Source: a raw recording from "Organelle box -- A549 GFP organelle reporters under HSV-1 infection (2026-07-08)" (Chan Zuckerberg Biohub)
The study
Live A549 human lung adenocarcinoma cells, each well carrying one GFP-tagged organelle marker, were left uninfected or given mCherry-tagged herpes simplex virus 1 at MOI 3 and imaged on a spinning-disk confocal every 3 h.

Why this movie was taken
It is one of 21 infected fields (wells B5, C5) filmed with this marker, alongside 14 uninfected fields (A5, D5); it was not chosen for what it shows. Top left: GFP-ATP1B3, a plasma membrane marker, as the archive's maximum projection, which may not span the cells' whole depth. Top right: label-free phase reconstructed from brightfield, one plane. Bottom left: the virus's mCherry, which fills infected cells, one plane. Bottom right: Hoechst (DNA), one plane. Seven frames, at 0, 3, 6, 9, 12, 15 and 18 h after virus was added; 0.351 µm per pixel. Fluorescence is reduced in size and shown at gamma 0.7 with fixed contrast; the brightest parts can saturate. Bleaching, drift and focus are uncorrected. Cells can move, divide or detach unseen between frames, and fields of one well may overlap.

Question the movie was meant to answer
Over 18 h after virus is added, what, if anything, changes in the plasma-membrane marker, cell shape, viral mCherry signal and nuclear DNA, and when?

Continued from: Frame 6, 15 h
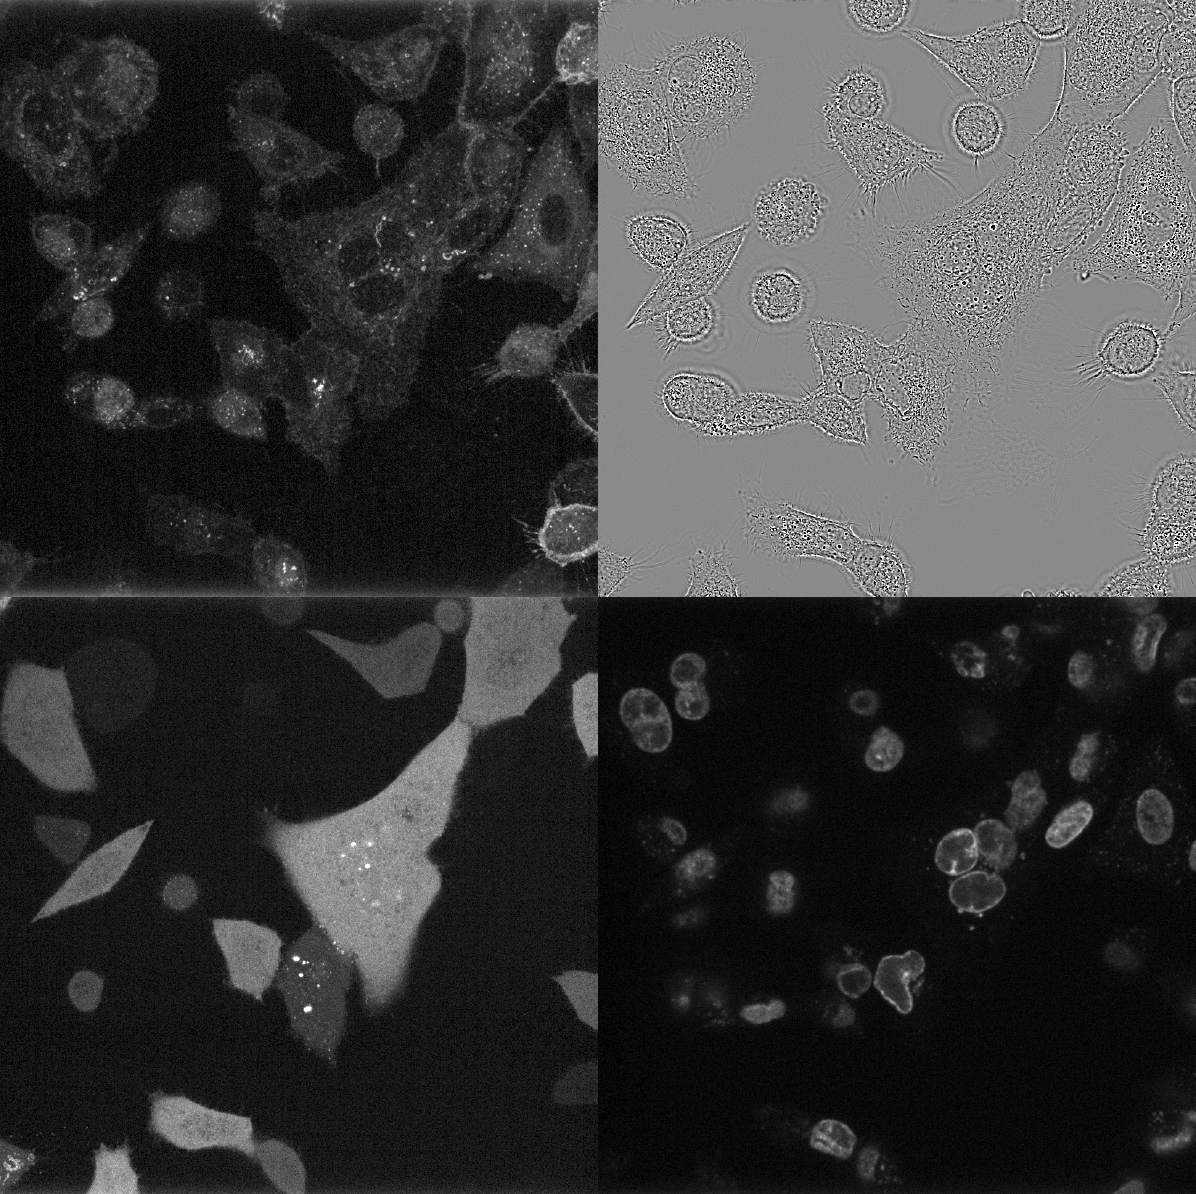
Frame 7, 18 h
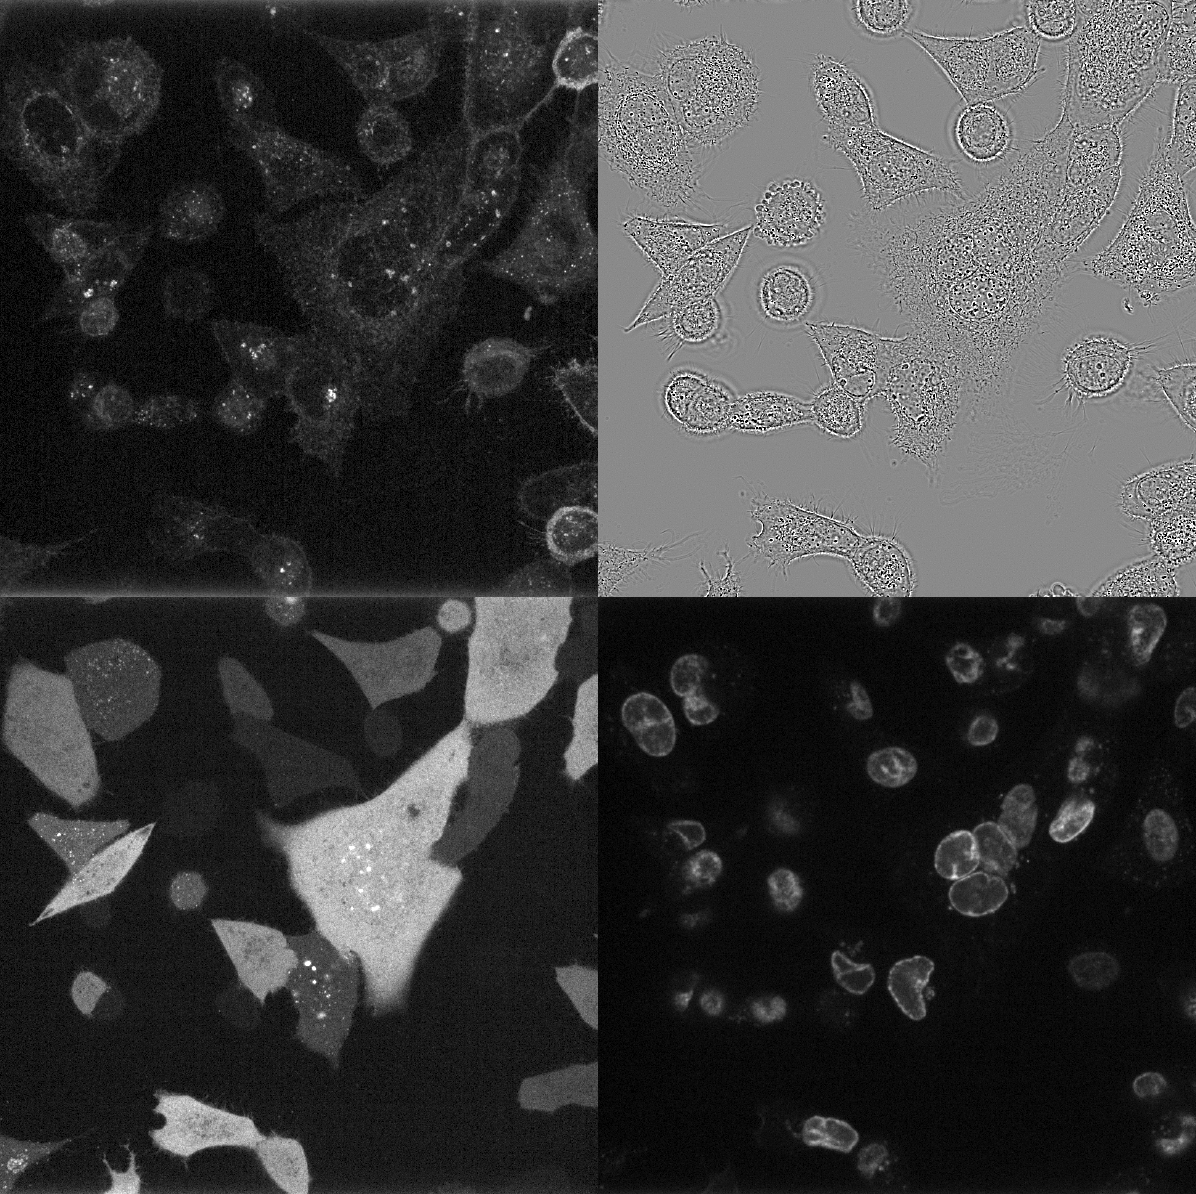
Viral gene expression is still becoming detectable in more cells. The lower cell of the triangular pair above the central mass, the round cell nearby and the cell along its arm cross the mCherry threshold, the pair's upper cell strengthens from a faint start, and earlier positives mostly brighten. Late onset need not mean new infection: one inoculum can switch on reporter in different cells more than 3 h apart (PMC5671993). The cell along the arm keeps a sharp brightness step, so it is not freely sharing protein with the mass. The arm's nucleus stays pressed against the other three, consistent with a four-nucleus syncytium.

A round cell at the left and another at the lower right flatten as mCherry rises, suggesting that contraction is often an early phase, followed by re-spreading. Other small round cells brighten and stay round. The right-hand spindle becomes fully round, still negative. At the bottom edge one bright cell retracts to spikes and a neighbour's margin turns ragged, perhaps from late adhesion loss.

DNA margination persists, the ring-like nucleus buckles into a cup, and the triangular cell's nucleus gains a rim. ATP1B3's curls are gone, leaving puncta and clearer perinuclear signal, probably retained in ER or internalised. Its signal per cell area is about 80% below 0 h, against 15–30% in uninfected fields, so bleaching explains only a minor part of the dim surface. A few cells, including the spindle, keep a bright ATP1B3 rim or fringe.

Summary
HSV-1 takes over these A549 cells in overlapping steps that differ between neighbours. At 0 and 3 h the cells form a motile, joined sheet with textured nuclei and no detectable viral reporter. By 6 h many pull in their margins, leave ATP1B3-positive retraction fibres and lose contacts, and ATP1B3 falls by about 30% per cell area, although mCherry is still at background. At 9 h mCherry becomes visible in a few cells, including a large central cell that gathers nuclei and probably becomes a four-nucleus syncytium. By 12 h about fifteen cells or masses are positive, and several contracted cells re-spread. From 12 to 18 h DNA collects at the rims of more nuclei, as expected if viral replication compartments displace chromatin. ATP1B3 shifts from contacts and fringes to puncta and perinuclear membrane; in the central mass it passes through a transient network at 12 h and curls at 15 h. A few cells remain reporter-negative at 18 h, and most of the sheet has separated.

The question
The movie dates the viral signal clearly: absent at 6 h, faint at 9 h, widespread at 12 h, then brighter and in more cells to 18 h. Shape changes start earlier, with contraction at 6 h and re-spreading from 12 h. DNA hints at change at 9 h, and margination is evident at 12 h and in more nuclei at 15 and 18 h. ATP1B3 dims from 6 h and loses some contact seams by 6 to 9 h, but upper-right seams persist, fading, to 18 h. Three uninfected fields instead fill their gaps, from about 70–90% to nearly complete cover, keep dividing, and lose only 15–30% of ATP1B3 per cell area by 18 h, against about 80% here and 75% in two other infected fields. Early contraction and most ATP1B3 loss therefore go with the infected wells. Nuclear Hoechst dims in uninfected fields too, so its general fall is not viral, whereas clear rims are much rarer there. The movie does not show whether viral gene expression or another part of the inoculum starts the contraction.

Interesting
1. Several cells contract before mCherry appears, then flatten as it rises; the right-hand spindle contracts but stays negative. Early viral products may weaken adhesion before a later phase restores spreading. The sequence is fairly sure, and uninfected fields make handling or light unlikely; the viral step is unknown. Compare UV-inactivated virus and acyclovir-treated wells, with an immediate-early reporter.

2. The central mass shares even mCherry across four nuclei, yet keeps sharp brightness steps against touching neighbours. The nucleus in its arm loses about 60% of its Hoechst between 9 and 12 h, as mCherry fills the arm, far more than its cluster neighbours. Fusion may be selective, and may expose a newcomer nucleus to viral proteins already made. I am moderately sure of the fusion, since two nuclei were already apposed at 0 h and overlap is possible, and less sure of the nuclear response, since focus could contribute. Photobleach mCherry to test continuity, mix differently labelled cells, and sequence viral gB and gK.

3. Nuclei within that mass differ in DNA rims, and the lower cell shows strong margination despite modest mCherry. Viral replication may progress nucleus by nucleus, not in step with cytoplasmic reporter. I am unsure, because focus affects single-plane rims. Image ICP8 and DNA in three dimensions.

